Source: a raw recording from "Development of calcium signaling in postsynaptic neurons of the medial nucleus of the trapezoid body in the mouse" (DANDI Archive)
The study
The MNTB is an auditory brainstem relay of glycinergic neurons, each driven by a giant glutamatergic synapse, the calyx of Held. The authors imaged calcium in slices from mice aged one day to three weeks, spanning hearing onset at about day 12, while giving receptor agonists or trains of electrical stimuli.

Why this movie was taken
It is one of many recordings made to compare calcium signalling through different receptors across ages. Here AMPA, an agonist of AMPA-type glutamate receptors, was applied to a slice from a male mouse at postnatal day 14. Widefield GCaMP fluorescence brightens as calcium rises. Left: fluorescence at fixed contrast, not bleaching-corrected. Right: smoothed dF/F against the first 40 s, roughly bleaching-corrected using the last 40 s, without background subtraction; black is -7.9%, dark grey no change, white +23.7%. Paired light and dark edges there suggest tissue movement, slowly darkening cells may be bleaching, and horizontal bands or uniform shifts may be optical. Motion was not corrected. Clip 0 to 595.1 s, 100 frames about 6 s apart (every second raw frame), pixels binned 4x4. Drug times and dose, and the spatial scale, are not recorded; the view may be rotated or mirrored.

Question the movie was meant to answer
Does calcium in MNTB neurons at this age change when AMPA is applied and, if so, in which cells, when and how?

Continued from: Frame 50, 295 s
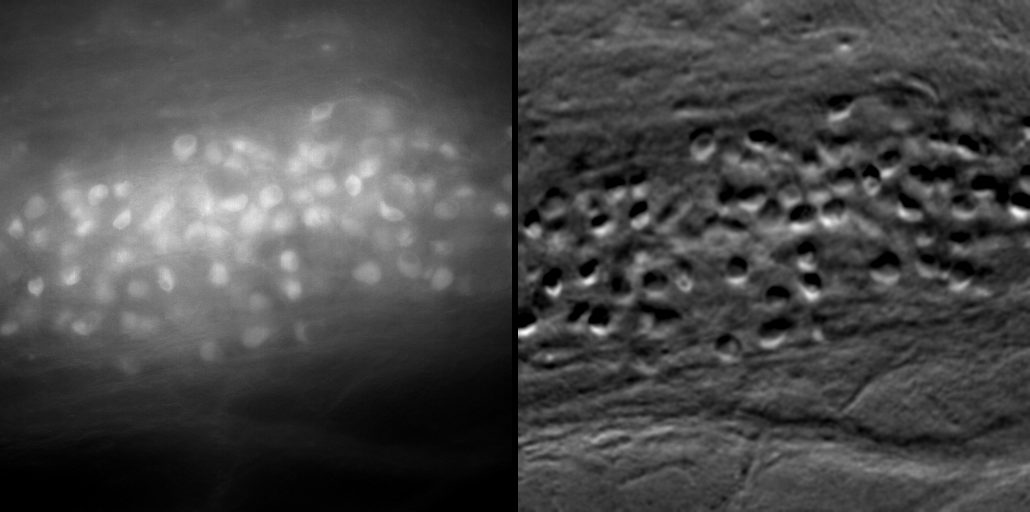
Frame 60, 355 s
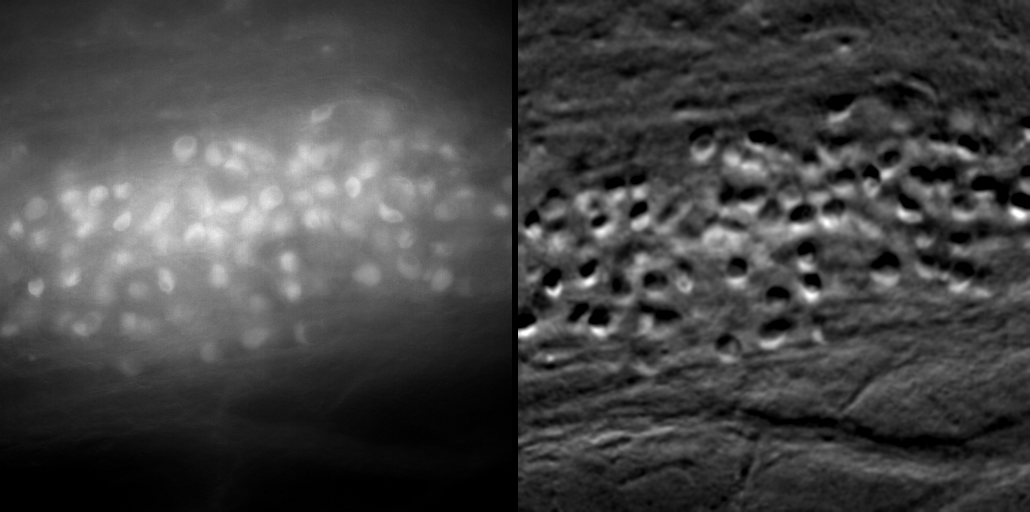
A subset of principal neurons now raises calcium, at staggered times rather than all together. A blurred soma in the dense middle of the nucleus brightens from about 313 s, fills almost completely by 337 to 343 s and stays light at 355 s. Somata near one margin follow a similar course, as do cells in other clusters, about ten sites in all from roughly 290 s onward. The clearest reach 8 to 11% above other somata. Several stand out better in the raw signal, where the brightness lies in cytoplasm around a darker nucleus.

The slice drifts at an even pace throughout, so focus alone should not make separate cells brighten within 20 to 30 s at different moments. Both flanks darken by 355 s while these somata stay light, so uneven light does not explain them. The central and marginal cells also brightened slightly more than their surroundings in the shared rise near 160 s, which favours repeated calcium entry in responsive neurons.

Delayed depolarisation by residual AMPA, bursts opening voltage-gated channels, or excitation through the local network could each cause this. The delay and scatter are unlike the first rise, so spontaneous activity or injury-related calcium entry also remains possible.

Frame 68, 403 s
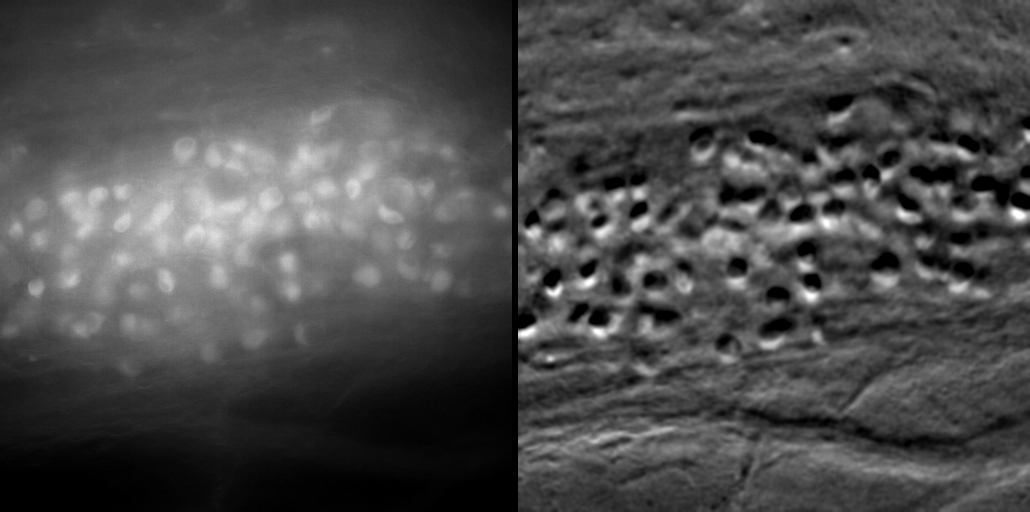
One more MNTB neuron raises calcium while the earlier ones plateau or start to recover. A soma at the cell-poor edge of the nucleus brightens from about 361 to 379 s, by some 7% relative to other somata, and its cytoplasm appears as a ring around a darker nucleus. Drift continues at an even pace, so a rise this quick is better explained by calcium entry than by focus, although the cell had also been coming gradually into view.

The blurred soma in the dense middle loses about a quarter of its excess over other cells by 403 s, as extrusion overtaking entry would do. The light cells near the nucleus margin hold more of theirs, so neurons differ in how long entry lasts or how well they clear calcium. Maintained depolarisation, residual AMPA current or poor calcium handling could each prolong the signal.

The flanks recover from their 355 s dip, crossing fibres and cell-poor tissue alike without matching brightening in the somata, which again fits uneven illumination. These responses remain confined to a few cells.

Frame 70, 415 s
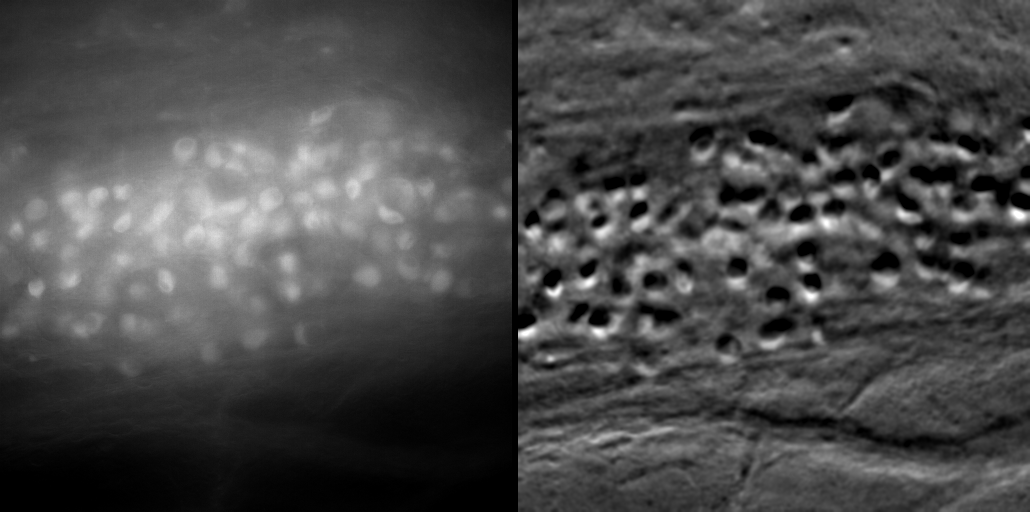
No MNTB soma starts a calcium rise over these 12 s. The blurred soma in the dense middle of the nucleus keeps fading slightly relative to other cells, so the decline that began after its peak near 343 s continues. The light cells near the margin, the small cell with the light rim and the soma that filled by 379 s remain above baseline.

The nucleus as a whole also dims by about 1.5%, somewhat faster than just before. That shared loss could be bleaching, less light or falling calcium in out-of-focus cells and neuropil, and it cannot be assigned to pumps and exchangers. The slice is still drifting slowly. The faster fade of the central soma is better evidence for recovery than its absolute brightness, and nothing here marks AMPA washing out.

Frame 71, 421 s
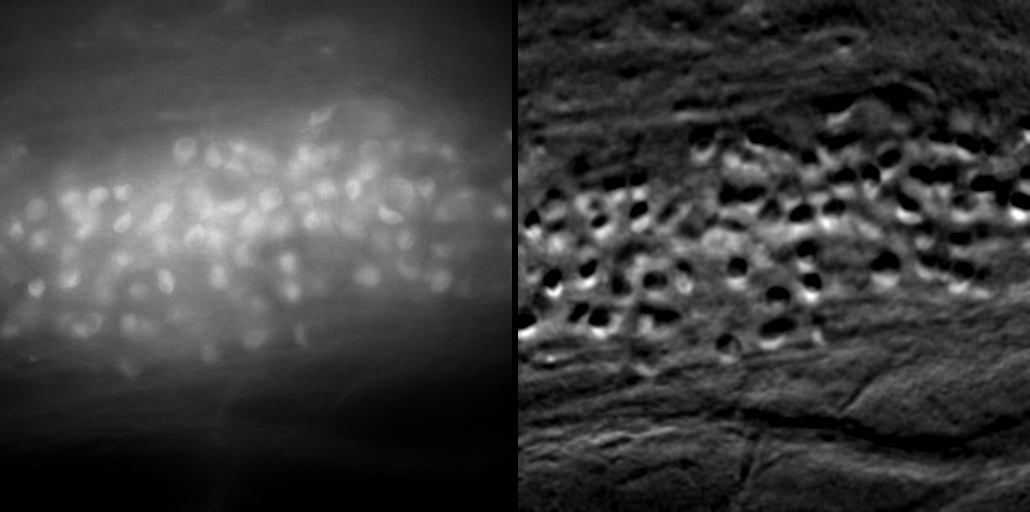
The MNTB neurons show no new calcium event over these 6 s. The blurred soma in the dense middle continues its slow fade, too small to see in one step, while the light cells near the nucleus margin and the small rimmed cell stay light. The displacement edges look unchanged because the continuing drift is very small over this time.

The flanking tissue on both sides darkens in one step, fibres and cell-poor areas together, while the middle of the nucleus hardly changes. Axons and glia would be unlikely to lose calcium in unison on both sides of steady neurons, so another drop in uneven illumination is the better explanation.

The light somata barely follow this dip, so flickering light does not create their raised signal. Their earlier quick, staggered rises still favour calcium, but this step adds no new evidence for it.

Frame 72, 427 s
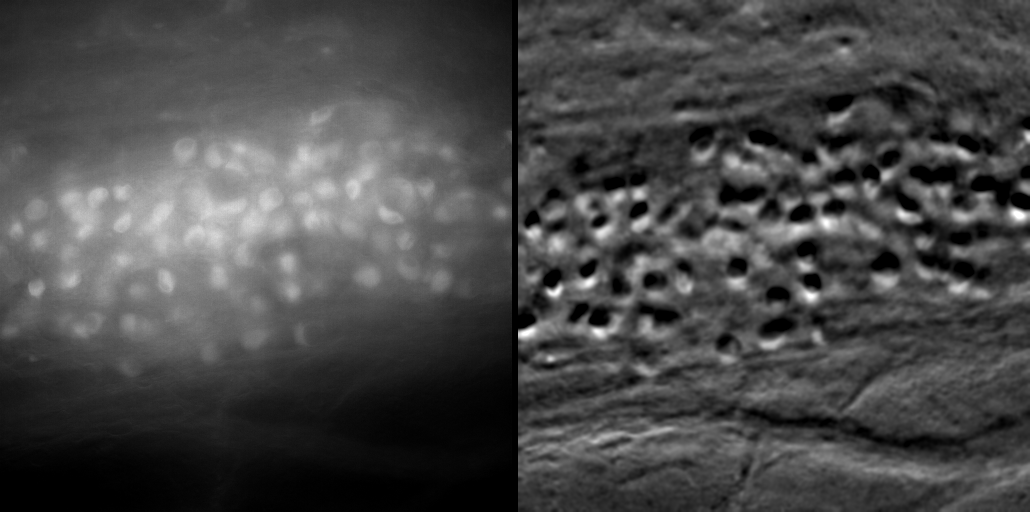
The MNTB neurons show no new calcium event over these 6 s. The light cells near the nucleus margin and the small rimmed cell keep their level, and the blurred soma in the dense middle is still above baseline although it has lost nearly half of its peak excess. The slice goes on drifting too slowly for one step to show.

The flanking tissue on both sides rebounds in one step, fibres and cell-poor areas together, reversing the dip at 421 s. Pumps and exchangers lowering calcium, and channels then raising it, in unison across axons and glia on both sides of an unchanged nucleus would be hard to explain. A brief loss and return of illumination in those regions is simpler.

The light somata ignored both the fall and the recovery, so their signal is not produced by that flicker. Some neurons are evidently holding raised signal longer than others, whether through continuing entry, slow clearance or a changed focus.

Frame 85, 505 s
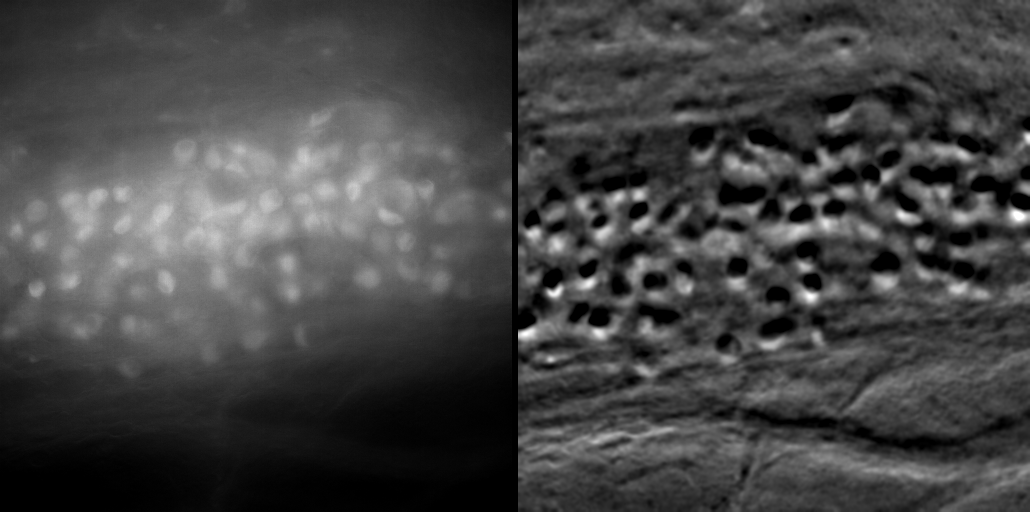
The MNTB neurons show no new strong calcium rise over these 78 s, and the earlier responses are partly clearing. The blurred soma in the dense middle fades to about a quarter of its peak excess over other somata. The cell that filled by 379 s loses part of its excess, and the light cells near the margin soften less. This uneven return fits extrusion overtaking entry at different rates in different neurons.

It cannot all be assigned to calcium. The raw signal falls by about 4% across the nucleus, dark edges deepen on several cells, and the slice drifts further, so bleaching and changing focus contribute. The small rimmed cell and the neighbour whose dark edge deepens are best read that way.

Some somata have now stayed bright for well over two minutes. Sustained weak entry, poor clearance in stressed cells, or coming into the focal plane could explain them, and no second shared rise like that near 160 s has appeared.

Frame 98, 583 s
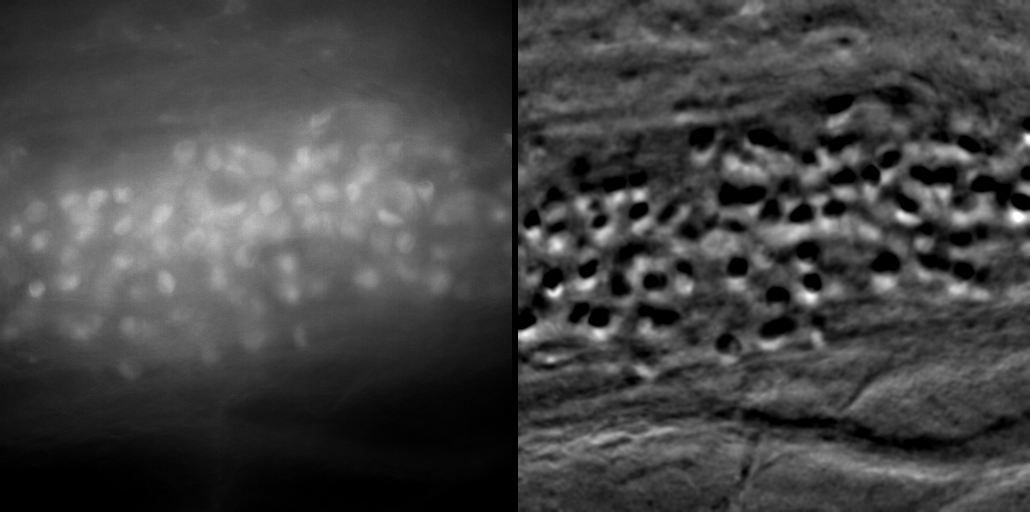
The MNTB neurons stay stable over these 78 s: no soma starts a clear calcium rise. The blurred central soma keeps only a small remaining excess and no longer falls relative to other cells, so its return has levelled off. The light cells near the nucleus margin keep more of theirs.

These persistent signals could mean balanced entry and extrusion, but a focus offset is at least as likely for what is left. The slice is still drifting, though more slowly, and deeper cells have come into view. That does not undo the quick, staggered rises seen between about 313 and 379 s, which a smooth drift explains poorly.

The tissue as a whole keeps dimming, mostly as bleaching would do. Because the final 40 s are used to correct bleaching, a slow maintained rise shared by all cells would be hidden. The brief shared rise near 160 s is too fast for that correction to create or remove.

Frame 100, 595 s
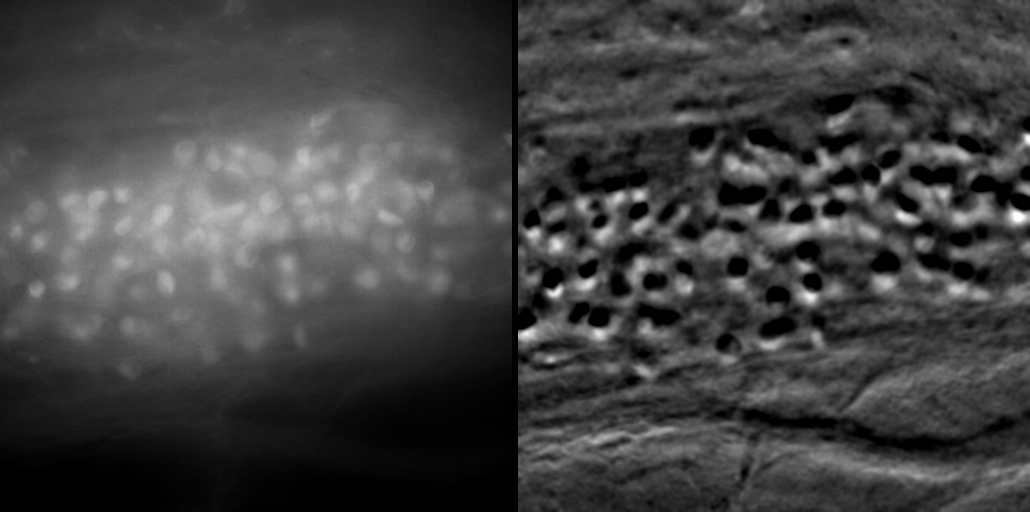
The MNTB neurons end the recording without a further calcium change. Over these 12 s no soma fills or clears, and the remaining light cells and the displacement edges around them look the same. The flanking tissue dims slightly, across fibres and cell-poor areas together, which fits uneven illumination or bleaching.

Over the whole movie the main calcium event was the brief rise from 144 s, strongest in one flank and spreading weakly through the nucleus by about 160 s, with one neuron rising far above the rest. A second neuron followed from about 204 s, and a scattered subset between about 290 and 379 s. Some of these cells recovered only partly, and drift in depth blurs how much of their late signal is calcium.

At P14, then, this slice shows a small, brief shared response consistent with AMPA. Resolved somata hardly exceed the tissue around them. Desensitisation, Kv1 channels limiting spiking, strong buffering or a short drug exposure could each keep it small. Lack of calcium permeability is a weaker explanation, because receptors at this synapse contain little GluA2 in other work (PMC6961283). Without a recorded drug time or an antagonist, the link to AMPA remains an inference.

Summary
MNTB principal neurons are normally driven by glutamate from the calyx of Held acting on AMPA receptors. Bath AMPA could raise their calcium directly, through GluA2-poor receptors, or indirectly, through voltage-gated channels. In other work, calcium enters these neurons mainly through AMPA and NMDA receptors and secondarily through voltage-gated channels (PMC3289649). Buffers, pumps and exchangers limit any rise.

The neurons stayed near baseline through 138 s. From 144 s fluorescence rose first in the tissue flanking one side of the nucleus, by about 8% at 150 s, then through the nucleus, peaking at 156 to 162 s and returning to its starting level by about 180 s. After allowing for bleaching, all 72 somata sampled rose, by about 4% on average, but so did the tissue between them, so much of this signal may come from neuropil, glia or out-of-focus cells. One soma in a close pair rose about 10% and recovered over more than a minute while its partner showed only the shared rise.

A second soma brightened between 204 and 228 s. About ten more sites brightened at staggered times from about 290 s, most clearly between 313 and 343 s, and one further cell between 361 and 379 s. Some recovered partly. The slice drifted throughout, by about half a soma diameter in all, and moved in depth, so slow lightening of other cells is unreliable. The flanks also flickered on both sides, an illumination effect seen in the same form in recordings of other slices.

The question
The movie gives a qualified yes. Calcium signal rises briefly across the nucleus between 144 and about 180 s, strongest towards one flank, with one neuron clearly above the rest. The shared rise is small and not resolved to individual somata. A subset of neurons rises again later, one by one.

AMPA is the likeliest cause of the first rise, because companion AMPA recordings from other mice, two at P14 and others at P7 and P8, begin to brighten at about 145 to 160 s. The two P14 slices respond more strongly, with averages near 8 and 13%, and for minutes, so this slice's response is weak and short. An NMDA recording from the same animal brightens by several per cent from about 155 s, so tissue from this animal could respond, although it does not prove that this slice was healthy. The drug's timing and dose are not recorded and no antagonist was used, so the link remains an inference. The late single-cell rises could be delayed responses, spontaneous bursts or injury.

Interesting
1. The rise starts in one flank and crosses the nucleus within about 10 s, fading as it goes. A drug front, spreading excitation or uneven receptor expression could do this. I am confident of the gradient, less of the cause. Dye in the perfusate, a reversed flow direction, tetrodotoxin and an AMPA antagonist would separate these.

2. One neuron rose for over a minute while its close partner showed only the weak shared rise, and others rose minutes later. Different receptors, channels, buffering or health could explain this. Filled nuclei can mark calcium-overloaded neurons in slices (PMC11232372), but focus hides that distinction here. Repeated AMPA with faster confocal imaging, calcium-channel blockers, a blocker of GluA2-lacking receptors and a viability dye would test it.

3. Drift roughly doubled in speed as the shared rise began. Perfusion is likeliest, but AMPA-driven ion and water entry could swell the tissue. I am confident of the movement and very unsure of swelling. Vehicle and antagonist controls, with depth stacks and a calcium-insensitive fluorophore, would separate swelling, drift and calcium.

